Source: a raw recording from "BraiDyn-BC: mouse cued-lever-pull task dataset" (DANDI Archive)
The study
25 water-restricted, head-fixed mice were trained over 15 sessions to pull a lever with the right forelimb within 1 s of a tone and hold it for water, during wide-field cortical imaging. The collection was made to relate cortex-wide activity to movement and to behavioural change during learning.

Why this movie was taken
It samples training day 10 in female VG1-GC#127 (VGluT1-Cre::Ai162, 207 days old), awake. GCaMP6s in excitatory neurons reports population calcium, not single cells, through intact skull. Olfactory bulbs top, visual cortex bottom, left hemisphere left. Left panel: blue-excited fluorescence, fixed contrast. Right panel: blue minus violet dF/F against each pixel's 25th percentile in the clip, -8.4% (black) to +30.2% (white); some blood-flow signal remains on vessels. Each frame averages 9 raw frames (about 0.3 s); clip 0 to 59.4 s; scale not recorded. Tones (0.2 s) with successful pull: 17.9, 38.0, 46.7, 57.3 s; missed: 3.9, 8.7, 25.2 s. Water: 18.7, 38.5, 46.8, 58.0 s. Longer pulls: 18.7-21.0, 39.4-42.8, 47.5-50.6 s; longer licking: 18.5-21.6, 38.1-42.2, 46.7-48.7, 57.7-59.3 s; shorter pulls and licks also occur between trials.

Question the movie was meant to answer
Does activity across dorsal cortex change around tones, pulls, licks and water, and if so where and when?

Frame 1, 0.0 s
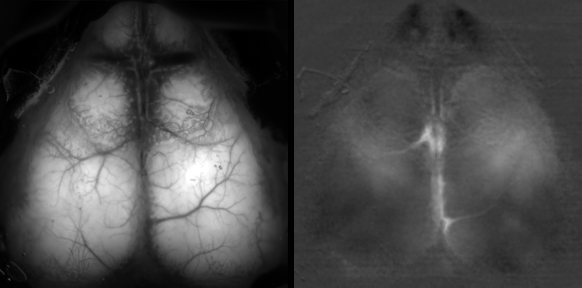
Through the intact skull we are watching the dorsal cortex of an awake mouse, from the olfactory bulbs back through frontal and motor areas, then somatosensory cortex, to visual cortex. VGluT1-expressing excitatory neurons carry GCaMP6s, so each patch sums calcium from many cell bodies, dendrites and axons, and the indicator's decay stretches brief spiking over several tenths of a second or more. From other work, a learned tone-pull-lick sequence should engage auditory input, then motor and somatosensory cortex; the right forelimb is driven mainly by the left hemisphere, while licking recruits both. The experiment asks how these areas change around tone, pull and water.

Nearly 4 s before the first tone, the cortex is already moderately active and uneven. Excitatory populations over somatosensory cortex sit above their quiet level on both sides, more broadly on the right, whereas posterior, visual cortex is near its low level and the olfactory bulbs are lower still. A short untrained-time pull is logged at 0.2 s, within this frame, so limb movement or the touch it causes is a likely source, though whisking or posture could add. The sharply outlined midline sinus and its draining veins, the strongest signal here, probably report residual blood-volume change or slight brain displacement rather than neuronal firing.

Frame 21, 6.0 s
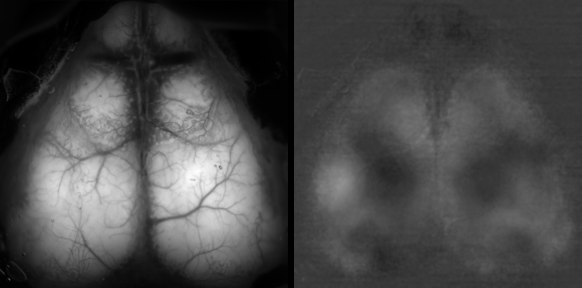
Excitatory cortex passes through short-lived network states, including two bilateral surges that each come just before the mouse licks. Paired somatosensory patches, raised around the pull at 0.2 s, shrink to small foci by about 1.2 s. At 2.1 s frontal, motor and lateral cortex switch on together, strongest on the right, in the frame before licking is logged (2.4-2.8 s). Lick preparation or an arousal shift is therefore likelier than sound. By 3.6 s most of the cortex is below its quiet level.

In the frame holding the missed tone (3.9 s), visual cortex rises on both sides, retrosplenial cortex more weakly, while lateral somatosensory cortex is still low. Within another 0.3 s, at 4.2 s, nearly the whole dorsal cortex is active, averaging about 13% above quiet, and licking follows at 4.5 s. The tone, lick preparation or both could drive this; since no timely pull follows, a cortex-wide burst after a tone does not ensure success. By 5.4 s the cortex is deeply quiet again, then at 6.0 s a left lateral focus and weaker medial frontal activity appear. The sinus peaks a frame after each surge, during the licks, which suggests a vascular or brain-displacement origin.

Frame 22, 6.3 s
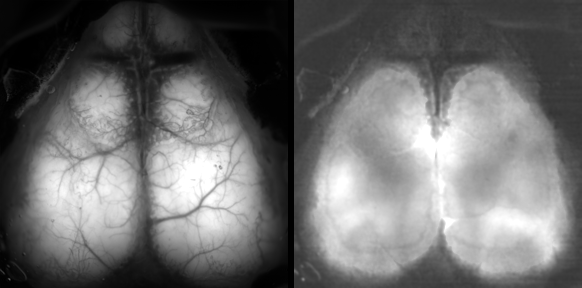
Excitatory populations across nearly the whole dorsal cortex now become active together within about 0.3 s. Both hemispheres rise from near quiet to an average of about 19%, while the olfactory bulbs and surrounding tissue change little, which argues against a simple illumination shift. The surge builds partly on existing activity: the left lateral focus persists and medial frontal cortex intensifies, but a strong band also appears at the front of right visual cortex, with a weaker left counterpart. Central somatosensory cortex rises too, yet remains relatively low on both sides.

This is 2.4 s after the missed tone and well before the next, so it is unlikely to be a direct sound response. Licking is logged from 6.4 s, within this frame, so movement initiation or the arousal that goes with it, recruiting shared thalamic, callosal and neuromodulatory inputs, is the likeliest drive. Hypersynchronous discharges occur in some GCaMP6 lines, but there they are usually weak or absent in visual cortex [PMC5604087]; the strong visual activity here argues against one without excluding it.

The midline signal rises with the cortex and spreads into adjacent medial tissue, so scattered neuronal fluorescence may contribute alongside vascular or motion effects.

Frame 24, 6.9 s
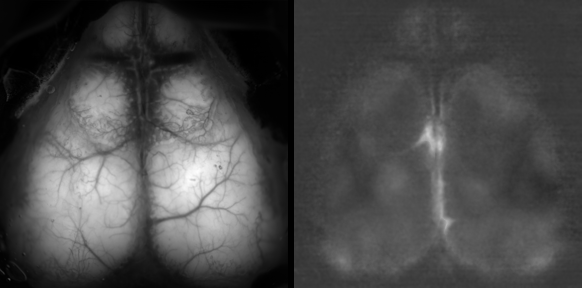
The excitatory network drops out of its cortex-wide surge almost as abruptly as it entered, although licking continues to 7.0 s. More than half the signal is gone within 0.3 s, and by 6.9 s most areas are near their quiet level. At first the left lateral focus and the band at the front of right visual cortex persist as dimmer copies, so the populations fall together. Weak paired patches in central somatosensory cortex and at the back outer edges of visual cortex then remain, perhaps tongue, limb or posture feedback or ongoing local activity unmasked by the fall.

Such a brief event suggests one synchronous burst at lick onset, probably ended by recurrent inhibition or loss of shared drive, rather than activity sustained through the movement. The fall is fast for GCaMP6s, but fluorescence before blood-signal correction falls just as quickly and the brain image barely shifts sideways, so correction or in-plane motion is unlikely to create it.

The sinus and its joining veins stay strong after adjacent cortex falls and while the mouse licks, favouring a vascular or displacement source for that outlined signal.

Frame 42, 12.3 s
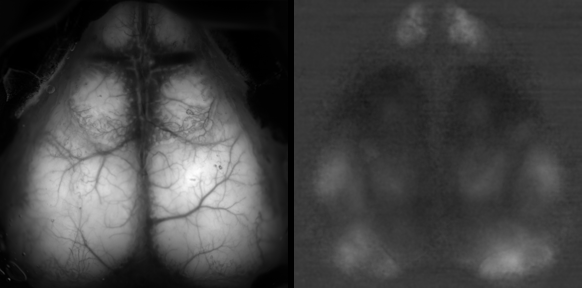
Excitatory cortex falls below its quiet level after the surge, then activity moves through a series of mostly paired regions. At 7.8 s the trough is deepest in lateral somatosensory cortex. Recurrent inhibition after the burst is plausible; extra light absorption by a delayed blood-flow response could add.

Paired medial frontal and lateral patches begin to rise at 8.1 s and are strong by 8.4 s, before the missed tone at 8.7 s, so this pattern is not tone-evoked. Across the tone, activity spreads along the frontal and retrosplenial midline and lateral patches fade, but no cortex-wide burst follows. A lick and a short pull are logged at 9.7 s and more pulling at 10.0-10.6 s, when somatosensory cortex rises on both sides, stronger on the right by 10.5 s and mainly right-sided at 11.4 s. Limb, trunk or mouth feedback is the likely source. By 12.3 s visual cortex, stronger on the right, and lateral patches dominate while frontal cortex is low.

The olfactory bulbs are raised at 7.8, 11.4 and 12.3 s but low in between, so they vary separately from cortex, perhaps with sniffing. The sinus jumps at 9.6 s, with the lick and pull, which ties it to movement.

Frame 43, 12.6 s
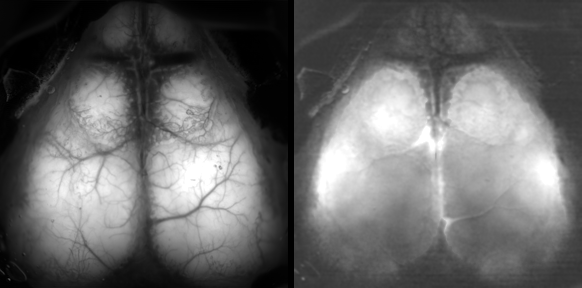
Excitatory cortex switches within 0.3 s from a back-weighted pattern to another bilateral surge, now weighted toward the front and sides. Frontal-motor populations, among the lowest at 12.3 s, become strongly active, with a distinct left focus, while both lateral somatosensory areas peak. Central and medial parietal cortex rise less. Visual patches and the olfactory bulbs lose their earlier prominence, so the change is not a uniform gain in signal.

This comes 3.9 s after the missed tone, and neither a lick nor a pull is logged within a second of it, unlike the surges at 2.1, 4.2 and 6.3 s. Whisking, facial movement or an arousal shift, none of them recorded here, is therefore the likelier trigger; a brief abnormal discharge, which in some GCaMP6 lines favours front and lateral cortex on both sides [PMC5604087], cannot be excluded. The left frontal focus is only slightly stronger than the right, so it is weak evidence for right-forelimb drive. The layout differs from the 6.3 s surge but resembles the 2.1 s one, so the cortex has more than one surge pattern.

The sinus and veins jump together with cortex, too fast for typical blood-flow coupling; motion or scattered neuronal fluorescence probably contributes.

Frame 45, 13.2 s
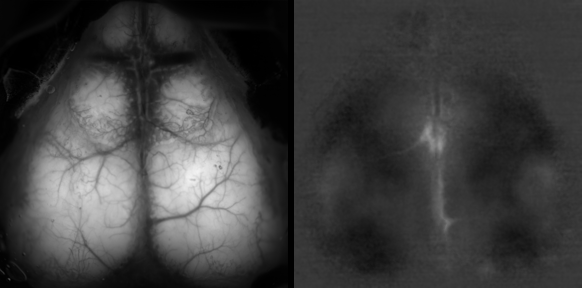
Excitatory cortex leaves this surge within about 0.6 s and drops below its quiet level over large areas. At 12.9 s the frontal-motor and lateral somatosensory populations are already much weaker, and the left frontal focus has blended into its surroundings. By 13.2 s only faint paired lateral patches stand out, clearer on the right, so probable whisker or mouth territory outlasts the frontal activity.

A brief drive that is withdrawn, with recurrent inhibition helping to end it, remains plausible. But the trough is deepest in posterior visual cortex on both sides, where the surge was weak, so inhibition or blood flow scaled to local firing cannot explain it alone; loss of the visual activity present at 12.3 s probably adds. Fluorescence before blood-signal correction falls as fast, so the correction does not create the drop.

The sinus dims but outlasts neighbouring cortex, again suggesting a partly vascular signal. No tone, water, lick or pull is logged here.

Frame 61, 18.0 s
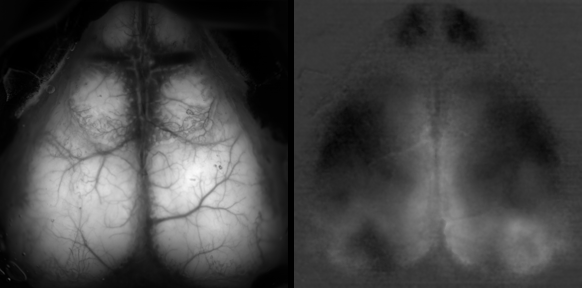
Excitatory cortex enters the first rewarded trial in a midline- and back-weighted state that was forming before the tone. A third front-and-side surge starts at 13.5 s, while central somatosensory cortex is still low, and peaks at 13.8 s as licking (13.8-14.4 s) and a short pull (13.9-14.6 s) begin. This surge therefore accompanies movement onset. Activity shifts to paired central somatosensory patches, stronger on the right, by 14.7 s, as the pull ends, then most of the cortex falls below quiet at 15.6 s. After a brief right lateral focus at 16.5 s, retrosplenial cortex along the posterior midline, outer visual areas and frontal cortex rise by 17.1 s, and the retrosplenial activity peaks at 17.4 s.

Around the 17.9 s tone the retrosplenial activity weakens but persists and a ring forms in right visual cortex, probably higher visual areas around a less active centre, while lateral frontal and somatosensory populations fall on both sides. That may be quiet waiting; no left motor activation is visible yet, and the pull has not begun.

The olfactory bulbs rise as cortex falls, then drop, again independently. The sinus is strong during the 13.8 s lick bout but not outlined beside active retrosplenial cortex, favouring motion or blood volume over scattered fluorescence.

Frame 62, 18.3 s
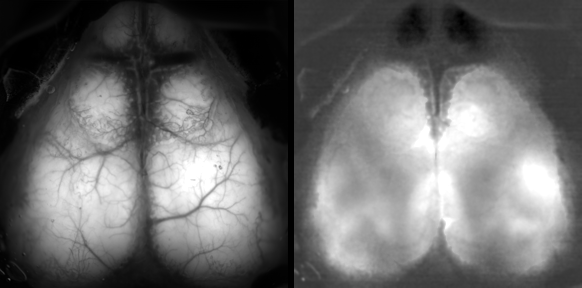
Excitatory populations across both hemispheres switch on together within about 0.3 s, just after the rewarded tone and before water is delivered. The lateral frontal and somatosensory areas that were lowest at 18.0 s are now strongly active, while the olfactory bulbs stay low, so this is a cortical surge rather than brighter illumination. The strongest foci are right lateral cortex, probably whisker-related or bordering auditory cortex, and right medial frontal cortex, probably secondary motor. Retrosplenial cortex intensifies on both sides, building on its earlier activity, while central somatosensory cortex rises less.

Licking is logged from 18.5 s, within this frame, and the long pull from 18.7 s, so tone-evoked arousal and movement preparation or initiation are the likeliest drives. The burst resembles the one at 4.2 s, which also came about 0.3 s after a tone and just before licking but ended in a miss, so it marks neither success nor the pull specifically. A similar broad surge at 6.3 s, with licks but no tone, suggests that lick-related drive matters at least as much as sound. The right-sided frontal peak does not fit simple left-hemisphere control of the right forelimb; preparation for licking, or whole-body movement, may dominate.

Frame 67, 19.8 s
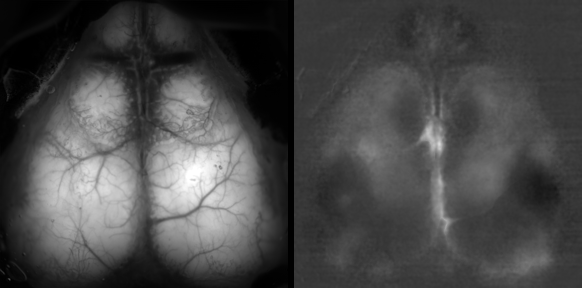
Excitatory cortex moves from a near-global burst at trial onset to a restricted sensorimotor state as water arrives and the mouse pulls and licks. The burst is only slightly weaker at 18.6 s, about half gone by 18.9 s and largely over by 19.5 s. From 19.2 s, lateral frontal and central somatosensory populations on both sides stay modestly raised, probably limb and mouth territories engaged by the movements. Medial frontal and lateral, probably whisker-related or auditory, areas go quiet and retrosplenial cortex weakens, while a band along the back of right visual cortex lingers.

The somatosensory activity is weaker but still present at 19.8 s, with pulling and licking continuing, so the large signal marks onset and a smaller one accompanies sustained action. Medial frontal quiet during licking suggests its earlier peak reflected preparation or arousal rather than lick execution. Lateral cortex, one of the strongest foci, becoming the lowest fits recurrent inhibition or withdrawn drive; delayed blood absorption could deepen that trough.

The sinus peaks at 18.6 s, after the cortex, and outlasts it while the movement continues, favouring a vascular or displacement contribution.

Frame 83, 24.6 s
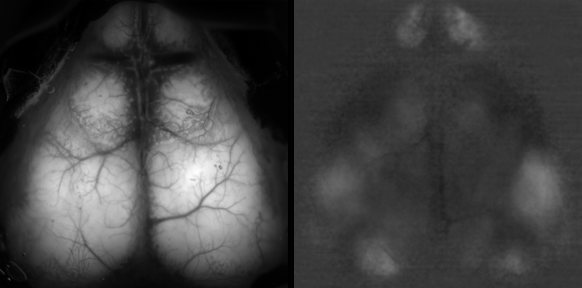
The cortex leaves the reward-consumption state and settles into a quieter one before the next tone. While the mouse pulls and licks, paired central somatosensory populations, probably limb and trunk territory, stay active and are somewhat stronger at 21.3 s, as the pull and licking end (both by 21.6 s). Ongoing touch and posture feedback probably sustains them.

By 22.2 s this gives way to weak, diffuse activity, with a band at the back of right visual cortex. Activity then concentrates over the next two seconds into lateral patches, probably barrel or auditory cortex and stronger on the right, plus paired posterior visual patches, while lateral frontal cortex falls. Since 24.6 s precedes the next tone and no lick or pull is logged after 21.6 s, this is neither sound-evoked nor task movement; whisking or an internally generated resting pattern could explain it.

The olfactory bulbs rise as the movement ends, stay high from 22.2 to 24.3 s, perhaps with renewed sniffing, and are fading by 24.6 s. The sinus stays strong through the movement, then drops within about half a second of its end, so behaviour-linked blood volume or brain displacement is likely.

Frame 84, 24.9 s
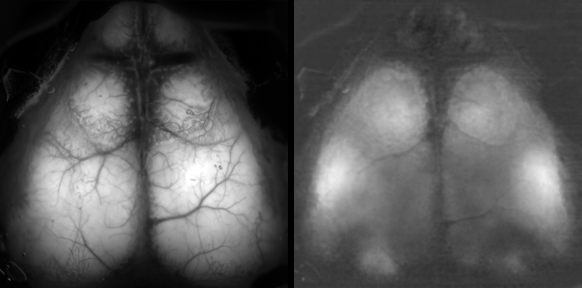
Excitatory cortex enters another bilateral, front-and-side surge within about 0.3 s, just before the tone at 25.2 s, so sound is an unlikely trigger. The lateral patches already active at 24.6 s, probably barrel or auditory cortex, intensify and become nearly equal on the two sides. Frontal-motor populations, until now near or below quiet, switch on with a slightly stronger left focus. Central somatosensory and parietal cortex rise less, while the posterior visual patches barely change and the olfactory bulbs fall, so regions are recruited selectively.

The pattern closely resembles 12.6 s and, less so, 13.8 s, strengthening the idea of a recurring state. No lick or pull is logged for more than 3 s before it, and body movement averages only about a third of the session mean over these seconds, so gross movement is an unlikely cause. Whisking, facial movement, anticipation or internally generated arousal remain possible, and an abnormal discharge cannot be ruled out.

The sinus and main veins stay dark against active cortex, so their earlier brightening is not an obligatory part of a surge. It is missing here together with movement, further weakening scattered neuronal fluorescence as its cause.

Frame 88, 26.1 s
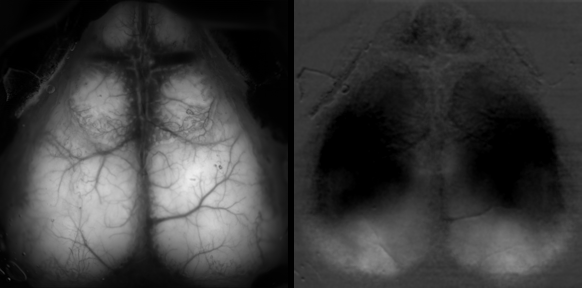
Excitatory cortex flips from the front-and-side surge to its opposite across the missed tone. Frontal-motor and lateral populations have already weakened in the frame at the tone (25.2 s), and by 25.5 s only faint left medial frontal and paired lateral remnants persist. Lateral frontal and somatosensory cortex then sink far below quiet on both sides, while visual cortex climbs bilaterally through 26.1 s; medial parietal cortex is relatively spared.

No cortex-wide activation follows this tone within the 1 s response window, unlike after the tones at 3.9 and 17.9 s. Those two bursts came with licking, on a miss and a success respectively, whereas no lick or pull is logged here. Sound alone therefore does not drive the burst; it more likely needs movement or the drive to move. The visual-high, lateral-low pattern resembles the frame at the missed tone of 3.9 s and may mark quiet waiting, though the fall began at or before the tone.

Withdrawn drive and inhibition are plausible. Delayed blood absorption could deepen the trough a little, but the trough is equally clear before blood-signal correction, and absorption does not readily explain the broad visual rise.

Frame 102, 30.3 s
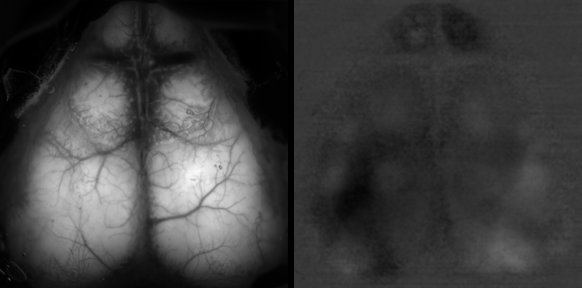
Excitatory cortex moves from the visual-dominated state after the missed tone into a bilateral somatosensory one, then goes quiet. By 26.7 s the lateral trough has largely refilled while visual cortex stays high, more on the left. So quick a recovery is hard to explain by slow blood absorption alone.

Somatosensory populations rise by 27.6 s and are strongest around 28.2-28.5 s as visual activity fades. Short unrewarded pulls are logged at 27.2-27.4 and 27.8-28.1 s, with a lick at 27.3 s, so limb movement and its touch and posture feedback are the likely source. By 28.8 s the activity resolves into separate central and lateral patches, probably limb, trunk and whisker territories, and visual cortex is weakly active again, so the two states are not strictly exclusive. These pulls bring no cortex-wide surge, so such a surge is not needed for a pull. The sinus brightens at 27.3 s with the movement and dims by 28.8 s while somatosensory cortex remains active, so it does not simply mirror neuronal firing.

The olfactory bulbs peak around 28.8-29.1 s, perhaps with sniffing. By 30.3 s most cortex is quiet but asymmetric: left lateral cortex is lowest, while right posterior visual cortex remains active.

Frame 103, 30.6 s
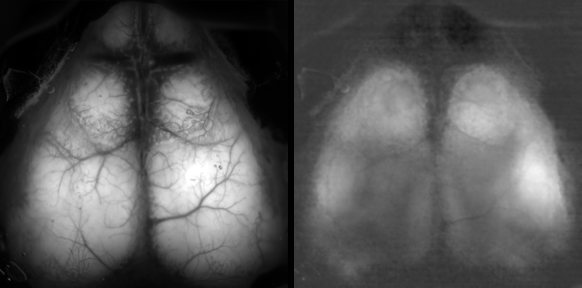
Excitatory cortex fires another bilateral front-and-side surge within about 0.3 s, 5.4 s after the missed tone and over 7 s before the next, so no tone or reward explains it. Licking is logged from 30.8 s and a short pull from 30.9 s, so preparation or initiation of an unrewarded lick and pull is the likeliest drive. Right lateral cortex, probably barrel or bordering auditory cortex, builds from a weak focus into the strongest site. Its left counterpart switches on beside what was the deepest trough, so that low state did not prevent recruitment. Frontal-motor populations rise on both sides, retrosplenial cortex weakly, while the posterior visual patch loses prominence and the olfactory bulbs stay low.

The frontal peak is now on the right, as at 18.3 s, unlike the slight left bias at 12.6 and 24.9 s. A right-sided peak just before a right-forelimb pull argues against reading frontal asymmetry as contralateral limb drive; a shared whisker, facial or arousal input with variable asymmetry is likelier. The layout is almost the same as at 2.1 s, also just before licking. The focus's sharp rear edge suggests that vessels or skull shape some detail. The sinus is still dim.

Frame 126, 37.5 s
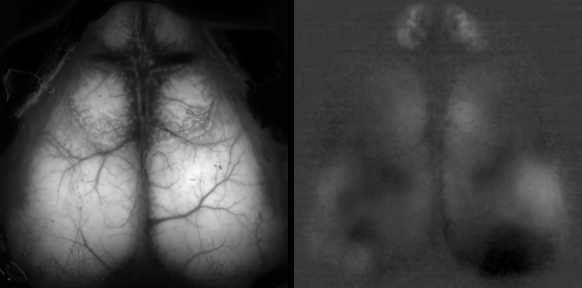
Excitatory cortex alternates between somatosensory and visual states and passes through two further surges before the next tone. Licking and short pulls last until 31.8 s, when weaker central somatosensory and posterior visual patches have replaced the surge. Lateral cortex falls into deep bilateral troughs at 33.0 s while visual cortex stays active, mainly on the right. At 33.6 s activity rebounds along the medial frontal and retrosplenial midline and in lateral cortex, spreading across both hemispheres by 33.9 s, as a lick (33.9-34.3 s) and pull (34.0 s) are logged. Its layout closely matches the first rewarded trial's onset at 18.3 s, though no tone occurs. Visual activity then peaks, stronger on the left, and outlasts a renewed somatosensory trough at 36.3 s.

This visual-high, lateral-low state arises here without a tone, so a recurring quiet state fits better than a response to a missed cue.

From 36.9 s a front-and-side surge builds, strongest in right lateral and medial frontal cortex at 37.2 s, with no lick or pull logged. By 37.5 s it has sunk to remnants, and right visual cortex is lowest. The surge begins about 1 s before the tone, so anticipation or arousal is plausible. The olfactory bulbs stay raised in patches through it.

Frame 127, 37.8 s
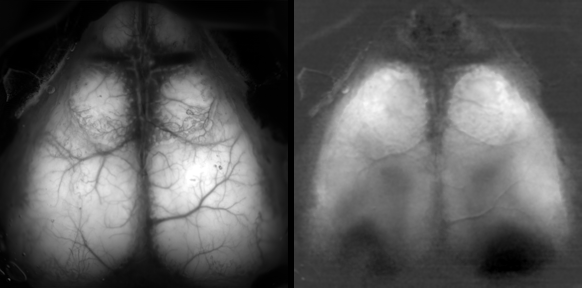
Excitatory cortex fires again within about 0.3 s, at the edge of the 38.0 s tone and only 0.6 s after the previous front-and-side surge peaked, with a brief dip between. Frontal-motor populations rise strongly on both sides, now peaking in lateral frontal cortex rather than right lateral cortex, while an active strip runs back through lateral, probably whisker- and mouth-related, somatosensory cortex. Central somatosensory cortex rises less. Visual cortex is not recruited: the right trough persists and a left one deepens, and the olfactory bulbs fall, so this is not a uniform gain change.

The frame includes at most the first 0.1 s of the tone and the cortex was already surging at 37.2 s, so a purely sound-evoked event is unlikely. Licking is logged from 38.1 s and a pull at 38.4 s, so mouth-movement preparation, likely with anticipation of the cue, is plausible; the lateral frontal weighting would suit orofacial motor cortex. The trial succeeds, so a surge around the tone does not prevent a timely pull.

The frontal zone's sharp rear edge and the outlines beyond the brain suggest that skull optics and slight motion shape some detail. The sinus stays dim.

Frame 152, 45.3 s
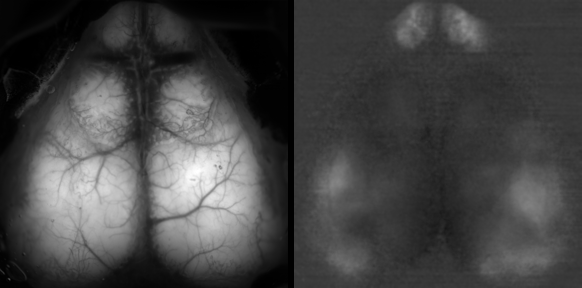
Excitatory cortex again passes from an initial surge to a sustained somatosensory state, then to quiet, as in the first rewarded trial. The surge is strongest at 38.1 s, as licking starts, and is waning by 38.4 s, around the pull and water. By 39.0 s frontal activity has weakened while paired central somatosensory populations, probably limb and trunk territory, are prominent, peaking by about 39.3-39.6 s as the long pull begins. They stay active at 40.2 and 41.4 s during pulling and licking, while medial frontal and lateral, probably whisker-related, areas sink. Touch and posture feedback probably sustains them, and the repeat supports treating onset and maintained action as separate states. They remain visible at 42.9 s, just after the pull ends, and are faint by 44.1 s; slow indicator decay or return movements could explain the tail. Near 43.5 s an arc along lateral frontal and lateral cortex briefly brightens on both sides, perhaps whisking or mouth movement after licking stops.

The sinus is strong through the movement and gone by 42.9 s, again suggesting blood volume or brain displacement.

By 45.3 s lateral patches, probably barrel or auditory, and posterior visual patches dominate, as at 24.6 s, probably a recurring resting pattern. The olfactory bulbs are already raised by 40.2 s, during licking, so their activity does not need licking to stop.

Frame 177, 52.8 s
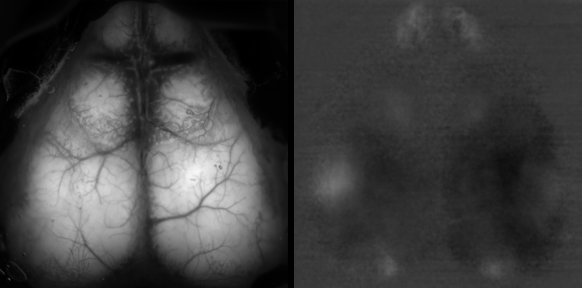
Excitatory cortex runs through a third rewarded trial, again moving from focal activity to a sustained somatosensory state and then to quiet. From 45.6 s the right lateral patch, probably barrel or bordering auditory cortex, grows steadily, more than doubling by 46.5 s, with a weaker left counterpart and paired medial frontal patches. Since this build-up starts about a second before the 46.7 s tone, it is not tone-evoked. The pull starts with the tone and water follows within 0.1 s, so an anticipatory pull is likelier than a reaction to sound, and the lateral build-up may partly be preparation. No cortex-wide burst marks this onset.

By 47.7 s, during licking and pulling, central and lateral somatosensory populations are active on both sides. They persist more weakly at 49.2 s while the pull continues between lick bouts, so forelimb or posture feedback probably contributes. A lateral rim of activity is strong at 50.7 s while visual cortex is low, and still visible at 51.6 s, after a last pull and lick near 51.1 s. By 52.8 s right somatosensory cortex is deeply low while a left lateral focus stands alone, showing that the hemispheres can separate.

The olfactory bulbs reach their highest level at 49.5-49.8 s while somatosensory cortex is still active, so bulb and cortex activity are not mutually exclusive.

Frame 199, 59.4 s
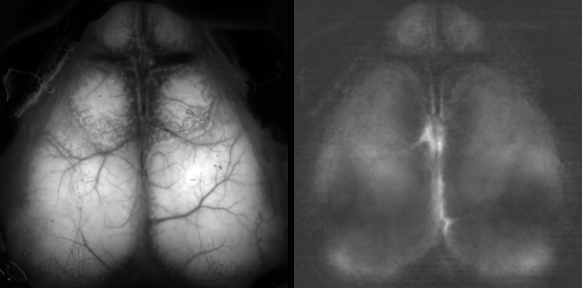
Excitatory cortex goes through an unrewarded movement, a quiet spell and then a fourth rewarded trial. A short pull (53.8-54.1 s) and a lick (53.9 s) occur without a tone, and at 54.0 s right frontal, right lateral and left visual populations are active while central somatosensory cortex is low. By 54.9 s activity is broad and bilateral, including somatosensory cortex, and by 56.1 s it has mostly collapsed. Movement and its sensory feedback are the likely cause.

At the 57.3 s tone, paired lateral and posterior visual patches dominate without a cortex-wide surge. A similar pattern at 24.6 s came shortly before a miss, so it does not predict success. Somatosensory and frontal activity starts to rise as licking begins (57.7 s), before water at 58.0 s; at 58.2 s it is bilateral, with medial frontal cortex weaker. Moderate somatosensory activity persists with licking and pulling to about 59.4 s, again fitting movement and touch feedback, though visual patches now accompany it.

The sinus brightens with the 53.8-54.1 s movement, before activity is broadest, and fades by 54.9 s, then returns with licking; brain displacement or fast blood-volume change tied to movement fits. Across trials, activity tracks behaviour more consistently than tones, but surges with no logged movement limit attribution.

